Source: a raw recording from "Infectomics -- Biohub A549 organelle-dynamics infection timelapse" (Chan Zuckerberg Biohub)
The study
Live human lung adenocarcinoma cells (A549) carrying a fluorescent organelle reporter are imaged in 3D over time on Mantis, a label-free and light-sheet microscope, uninfected or infected with Zika or dengue virus. With this marker, the listed conditions are uninfected and dengue at MOI 5.

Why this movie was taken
It is one of 12 uninfected control fields (wells B1 and B4), with no virus or vehicle added, for comparison with infected wells. It was not chosen for what it shows and may be uneventful. Top panel: light-sheet fluorescence, green = TOMM20 (mitochondria). A viral sensor (magenta) is listed, but this well shows only background there, so its cells appear to lack it. Bottom panel: label-free phase of the same field, one plane. 0.189 µm per pixel; 50 frames, 28 min apart, from 4.5 to 27.37 h after the other wells were infected (taking the archive's time as the first frame). Fluorescence is a projection that may not span the whole cell depth, reduced in size, at gamma 0.7 and fixed contrast; the brightest parts can saturate. Bleaching, drift and focus are uncorrected. Fields of one well may overlap.

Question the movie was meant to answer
How do the mitochondria and the cells look and behave over about 23 h without virus?

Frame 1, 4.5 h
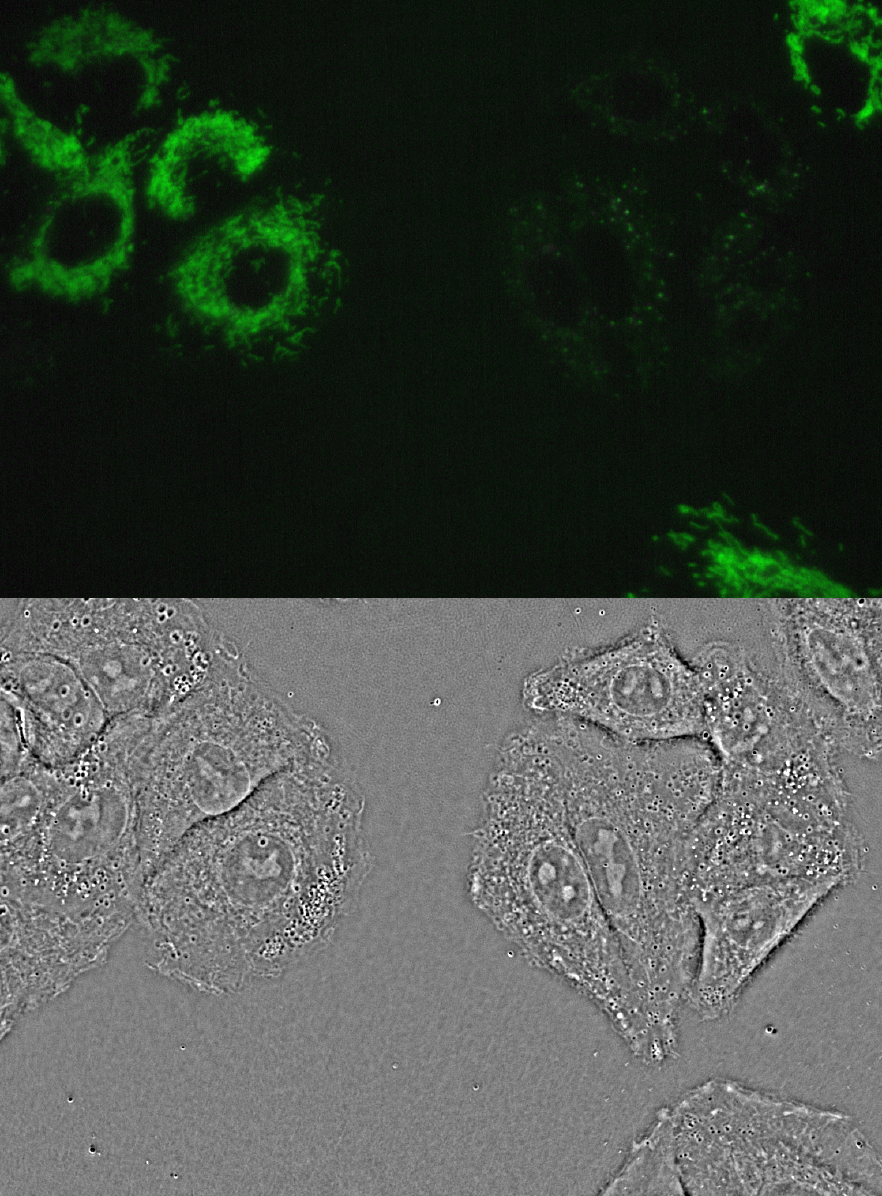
These A549 cells are lung epithelial cancer cells that grow in flat islands, and their TOMM20 reporter marks the mitochondrial outer membrane, where TOMM20 normally serves as a receptor for imported proteins. Mitochondria continually fuse, divide and travel, mainly along microtubules in mammalian cells, so their layout reflects both energy metabolism and cytoskeletal organisation. Dengue is reported to disturb mitochondrial dynamics; this uninfected well shows how much the network changes through growth, migration and division alone.

At 4.5 h the cells look healthy and in interphase: nuclei are smooth-edged with prominent nucleoli, and thin lamellae spread onto open substrate at the island margins. In the left island, mitochondria pack densely around the nuclei and thin out into separate short tubules toward the periphery, leaving the outermost lamella nearly empty. One cell holds its mitochondria in a crescent on one side of the nucleus, away from the border with its neighbour below.

Reporter level varies greatly. Most of the right-hand island shows only faint haze and puncta, yet phase shows intact cells there, so they probably express little reporter rather than lack mitochondria; the puncta could be autofluorescent lysosomes. Refractile granules, probably lipid droplets or other vesicles, cluster in several cells.

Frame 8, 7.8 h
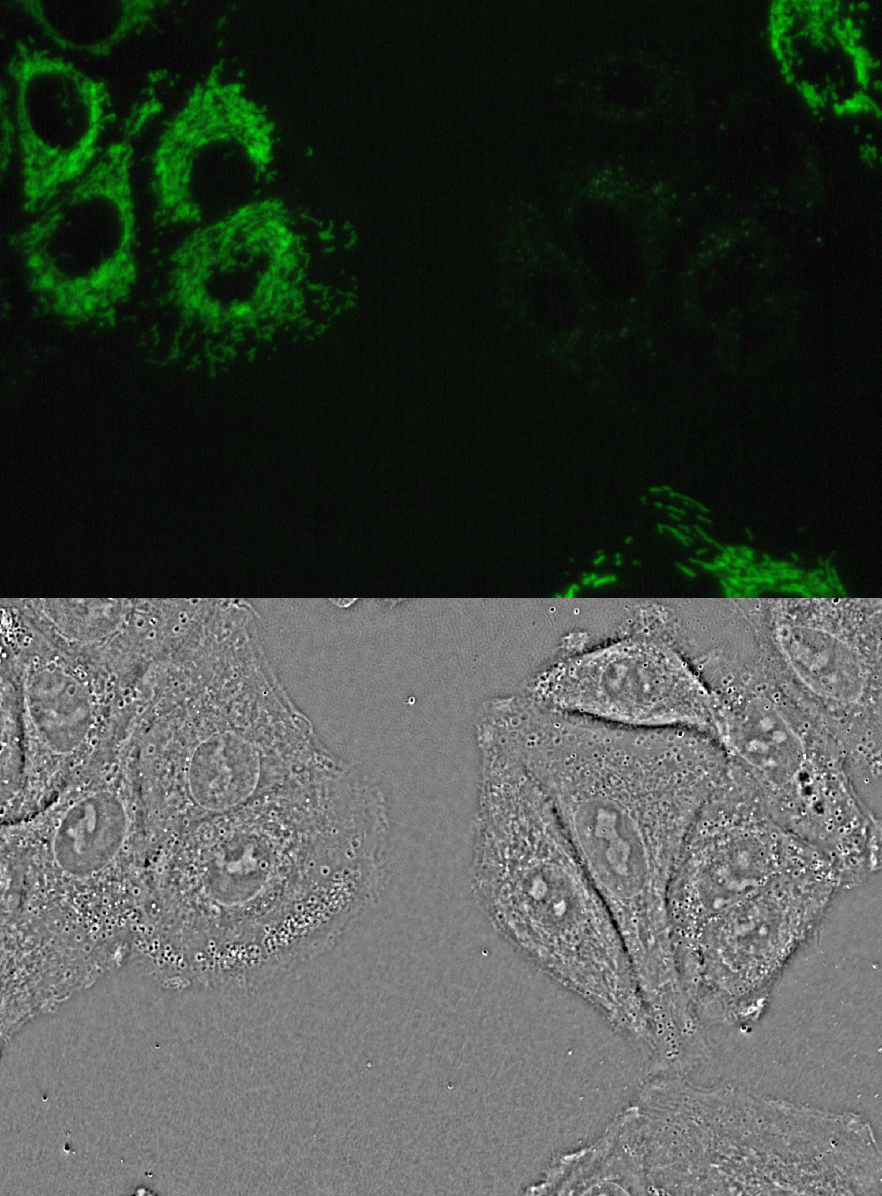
The cells are spreading and tightening contacts within and between islands, with mitochondria repositioning as they do so. In the left island, the lower cell pushes its lamella onto open substrate, probably by actin polymerisation, and more separate tubules now lie in the outer cytoplasm. Its mitochondria stay tubular around the nucleus, so this looks like redistribution rather than fragmentation. Its granules go from a cluster on one side to an arc along the lower margin, near the edge of the mitochondrial zone; directed transport or cytoplasmic flow could do this.

The steep border with its upper neighbour flattens, yet that neighbour keeps its mitochondrial crescent, so its asymmetry lasts hours and does not depend on that raised edge. Other cells differ: in the steep-bordered cell nearer the field edge, a crescent on one side of the nucleus at 5.9 h becomes a ring by 7.8 h as those borders soften.

The lower cell, at the bottom of the field, advances to meet the tail of the right island by about 5.4 h, and the two stay in contact. The right island's puncta fade while its cells look intact, which may be bleaching or focus. No cell divides or dies.

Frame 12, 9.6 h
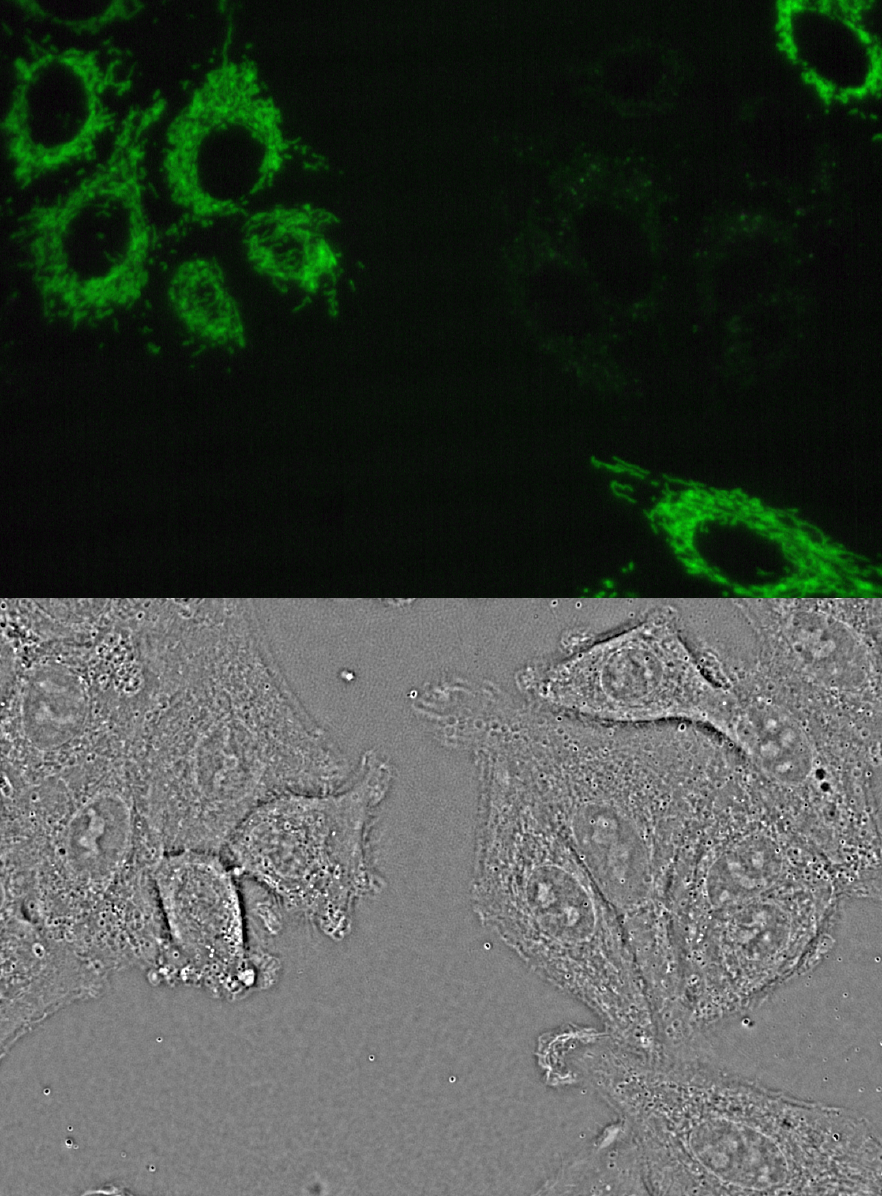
The lower cell of the left island divides, the first mitosis here. It is still flat with a visible nucleus at 8.7 h, fully rounded on radiating retraction fibres at 9.2 h, and two separate cell bodies by 9.6 h. Rounding usually reflects loosened adhesions, cortical actomyosin tension and osmotic pressure, making room for the spindle. At 9.2 h its mitochondria are short pieces scattered through the sphere with no nuclear void, consistent with nuclear envelope breakdown and mitotic fission, which in other cells involves CDK1-driven activation of Drp1. Scattering helps both daughters inherit mitochondria, and both have them, with tubules visible again in the outer daughter. That daughter respreads with a ruffled edge while the other stays taller; abscission cannot be judged.

The upper neighbour's crescent, which I called stable, starts extending around the nucleus by 8.7 h and encircles it by 9.6 h. It began before rounding, so freed space can be only part of the cause.

The right island's middle cell extends a new lamella toward the gap.

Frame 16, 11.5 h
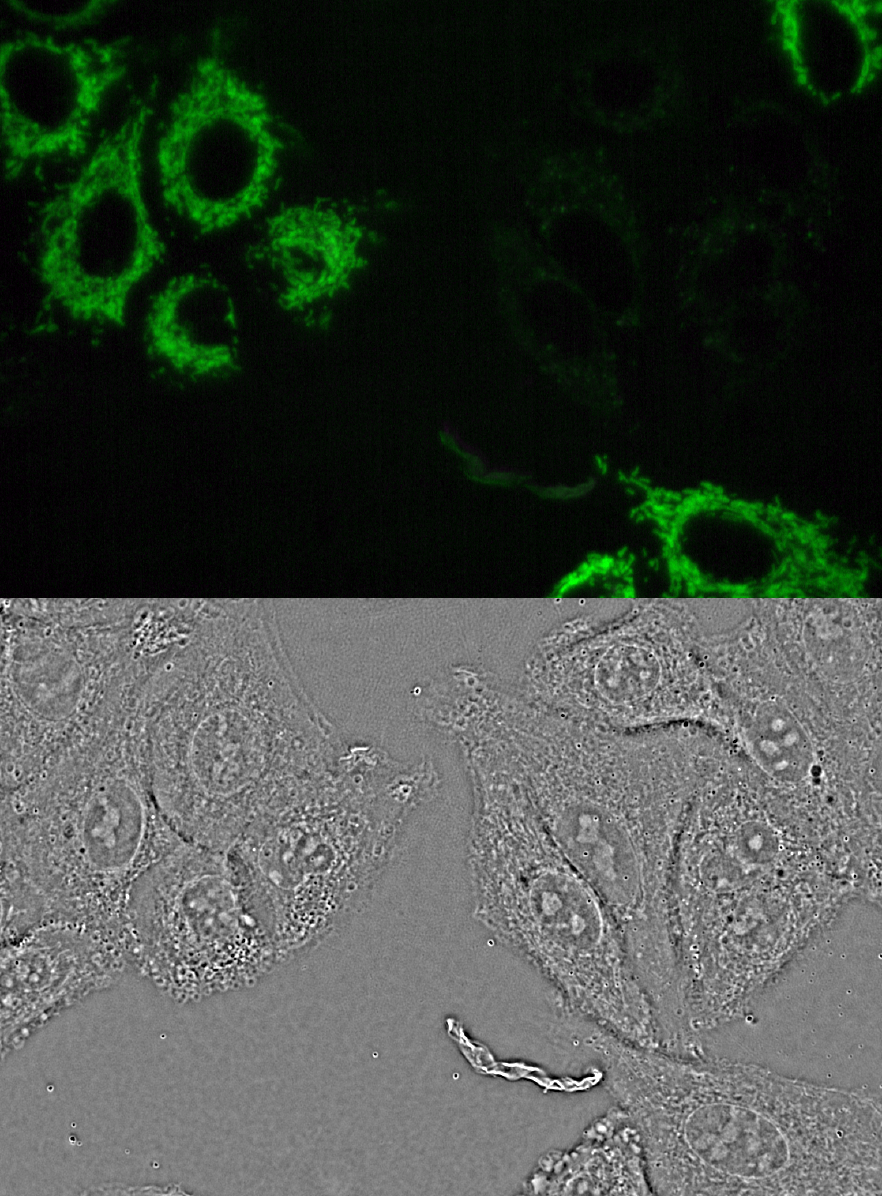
Both daughters return to interphase: they flatten, and by 11.5 h nucleoli are distinct in both, implying that nuclear envelopes have re-formed and rRNA transcription has resumed. As they spread, tubular mitochondria reach outward at 10.1–10.6 h, then draw back toward the nuclei although the lamellae remain. Their layouts diverge: the inner daughter packs mitochondria in a crescent away from its sister, while the outer keeps many across its nucleus. Unequal centrosome position or cell height could explain this. The upper neighbour's ring persists, so its redistribution outlasts the division.

The bottom cell of the right-hand island loses its ruffled front by 10.6 h; its long mitochondrial tail thins and shortens afterwards, probably following the collapsing protrusion.

Two more cells probably divide at the field edges. One at the left is rounded at 10.6 h and flat by 11.5 h; a reporter-positive one at the bottom rounds, blebs and begins respreading. Both are cut off, so sisters cannot be confirmed. The faint strand nearby, fluorescent in both channels, is probably debris.

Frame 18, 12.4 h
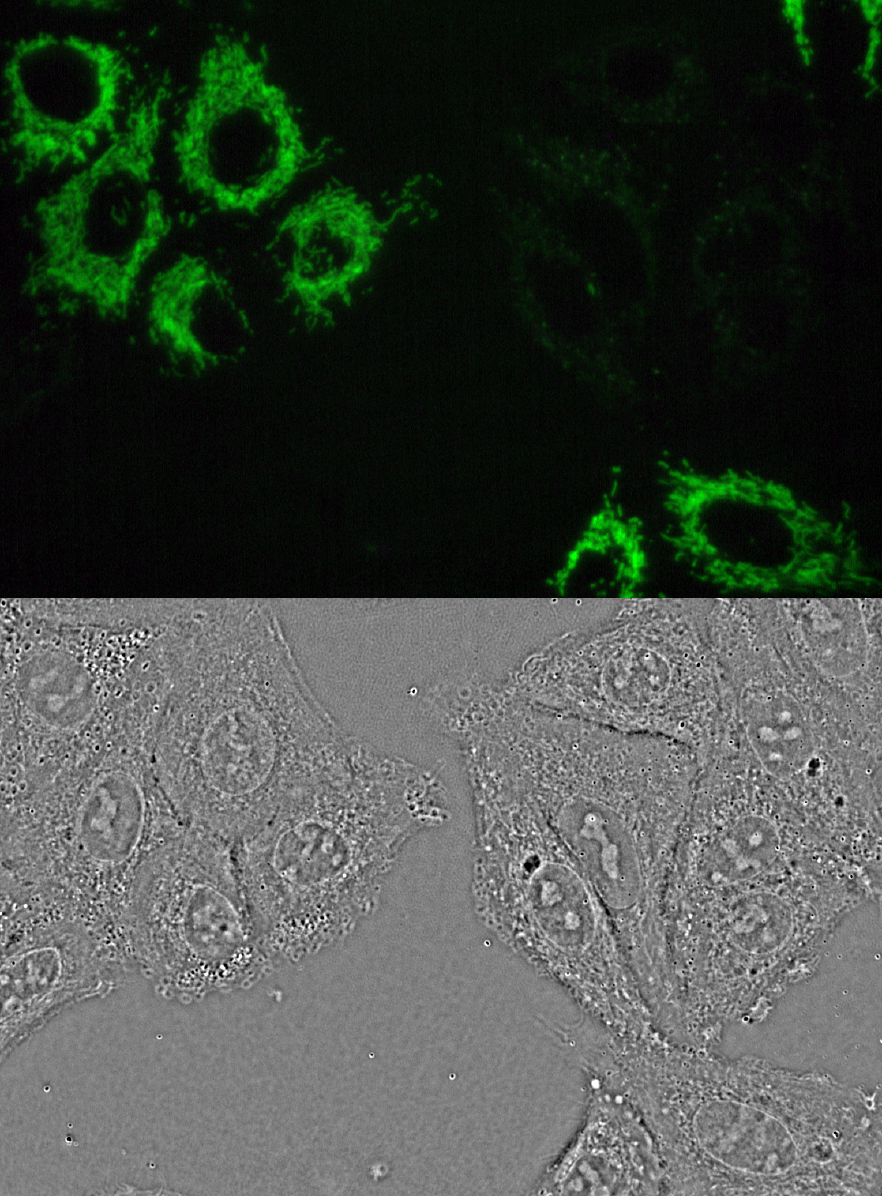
The two daughters continue respreading, and their mitochondria follow. In the outer daughter, short separate tubules enter the protrusion facing the gap by 12.0 h and are still there at 12.4 h, probably carried along microtubules. Mitochondria over its nucleus had built up since 10.1 h and are densest at 12.0 h; by 12.4 h they ring it with only a few lying across. Because that cover grew while the cell was flattening, loss of height alone does not explain it, and mitochondria probably also slide over and off the nucleus. The inner daughter keeps its crescent, with only sparse tubules on the sister-facing side, so its asymmetry outlasts rounding and may reflect centrosome position.

The reporter-positive cell at the bottom edge also recovers, losing most of its blebs and drawing into a taper beside its neighbour. Mitochondria arch around its nucleus and enter that taper. A sister is still not visible.

The strand vanishes by 12.0 h, supporting debris. The neighbour it touched shows a folded edge then that smooths by 12.4 h, perhaps a brief ruffle.

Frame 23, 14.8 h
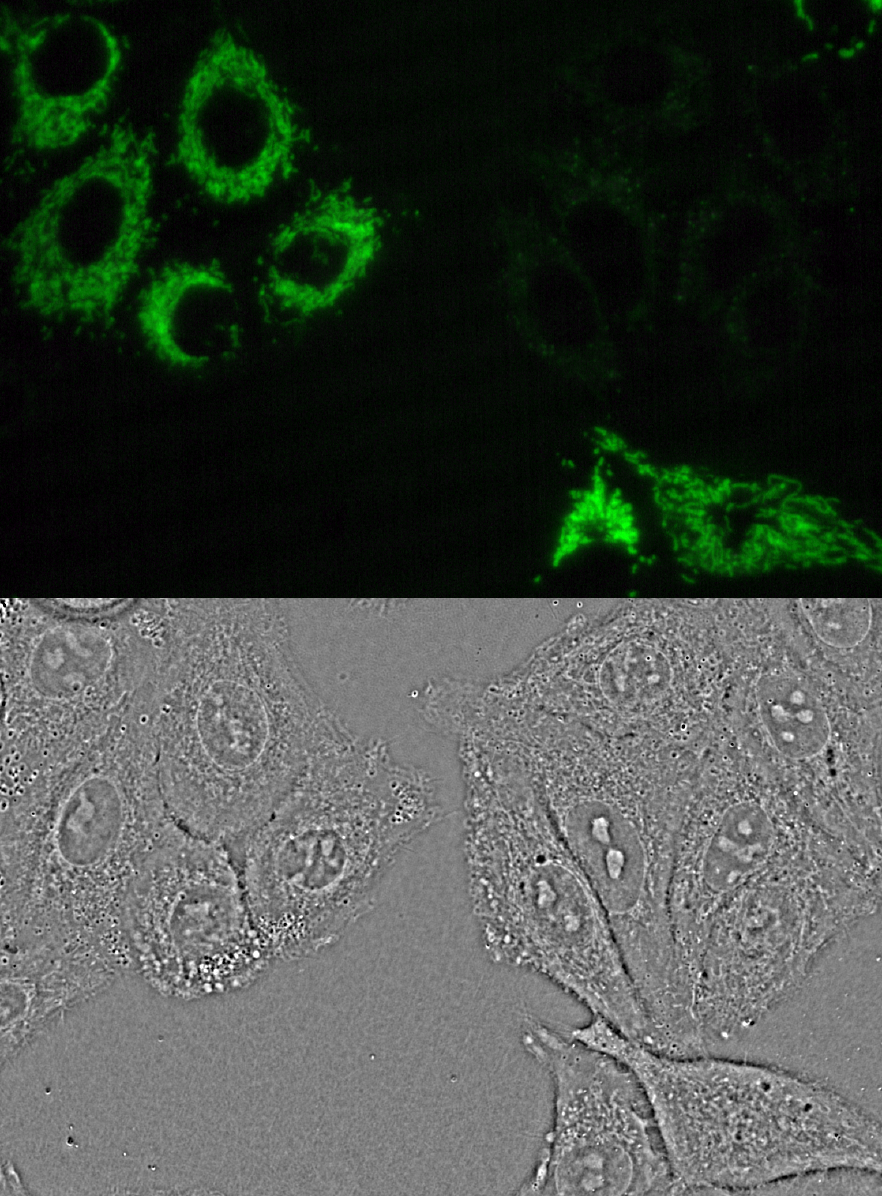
The bottom cell of the right island goes through a second cycle of protrusion and withdrawal. From 12.9 h it pushes a narrow process past its neighbour into the gap; scattered mitochondria reach the tip first, and by 13.8 h a nearly continuous file links them to the main network, probably along microtubules. The process is still extended at 14.3 h but has drawn back by 14.8 h, when the cell body is taller, with steep, concave edges, and its nucleus is hard to make out. Mitochondria now lie across much of the nuclear area, as expected if a contracting cell thickens. This could be actomyosin contraction or early mitotic rounding; the long tubules argue against mitotic fission having begun.

Above the left island, another cell is rounded at 14.8 h, probably in mitosis, but the field edge cuts it off.

The bottom cell's edge-cut neighbour spreads a lamella beside it while its mitochondria gather into a dense cap above the nucleus.

The outer daughter withdraws most tubules from its protrusion; the inner keeps its crescent. In the right island, the steep border below the uppermost cell flattens by 14.8 h, suggesting a relaxed or remodelled overlap.

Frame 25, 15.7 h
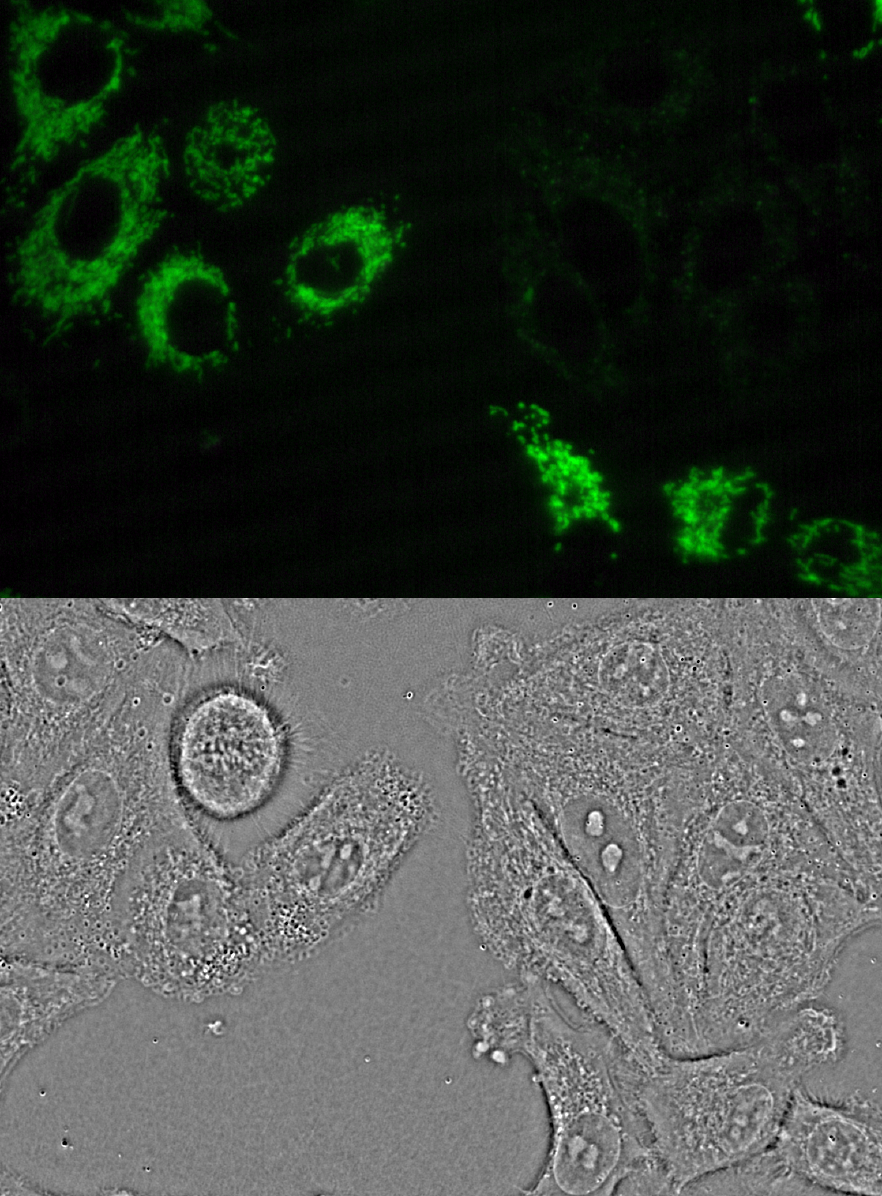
Two cells undergo mitosis about half an hour apart. The bottom cell of the right island splits into two bodies by 15.2 h. By 15.7 h both are flattening, the inner one with a visible nucleus and nearby ruffled protrusion, and both have inherited mitochondria. Its thickening and indistinct nucleus at 14.8 h were therefore probably early mitosis. Its mitochondria were long threads then and short pieces in both daughters at 15.2 h, so fission and full rounding probably fell between frames.

The left island's upper neighbour is flat with a nucleus at 15.2 h but a sphere on retraction fibres by 15.7 h. Its mitochondria are short pieces around a small central clearing, perhaps excluded by spindle and chromosomes. Its withdrawal opens a gap beside the outer daughter, which narrows and elongates. The rounded cell at the upper edge respreads, reporter-positive and blebbed at 15.2 h; a sister cannot be seen.

The inner daughter's crescent now nearly encircles its nucleus, so that asymmetry too is temporary. The edge-cut cell keeps its nucleus and nucleoli while its protrusion blebs. Its mitochondria are short and rounded; most that could be resolved were already short after it respread, so this may be incomplete recovery from its probable mitosis rather than fresh fission.

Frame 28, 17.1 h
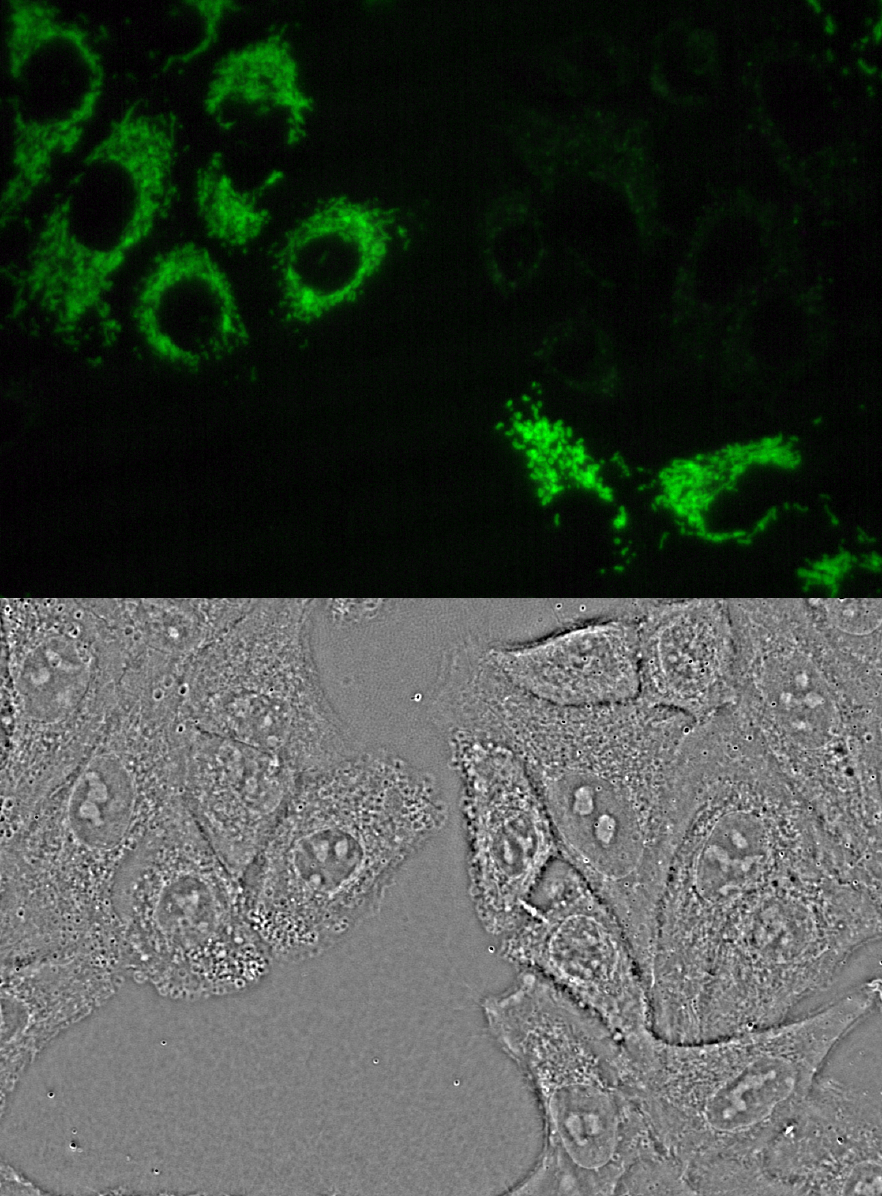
Three cells divide within about an hour. The left island's rounded cell has cleaved by 16.2 h, and both daughters are flat with nuclei by 16.6 h. By 17.1 h each gathers its mitochondria into a cap facing away from its sister, as expected if mitochondria follow centrosomes left at the old spindle poles. The uppermost cell of the right island and the cell bordering the gap are flat at 15.7 h, round at 16.2 h and paired by 16.6 h. At 17.1 h nuclei are visible again, and a bright bar between the gap-side sisters is probably a midbody, so abscission may be incomplete. Faint perinuclear rings in these daughters favour low reporter expression over autofluorescence alone.

The left island's outer daughter turns coarsely granular with a scalloped margin at 16.6 h and is already relaxing at 17.1 h, a brief contraction with its nucleus intact.

The inner daughter of the earlier right-island division elongates, and tubular mitochondria fill its new process. The edge-cut cell stops blebbing but keeps round mitochondria, so its fragmentation outlasts the blebbing without visible death. The inner daughter of the left island completes its mitochondrial ring.

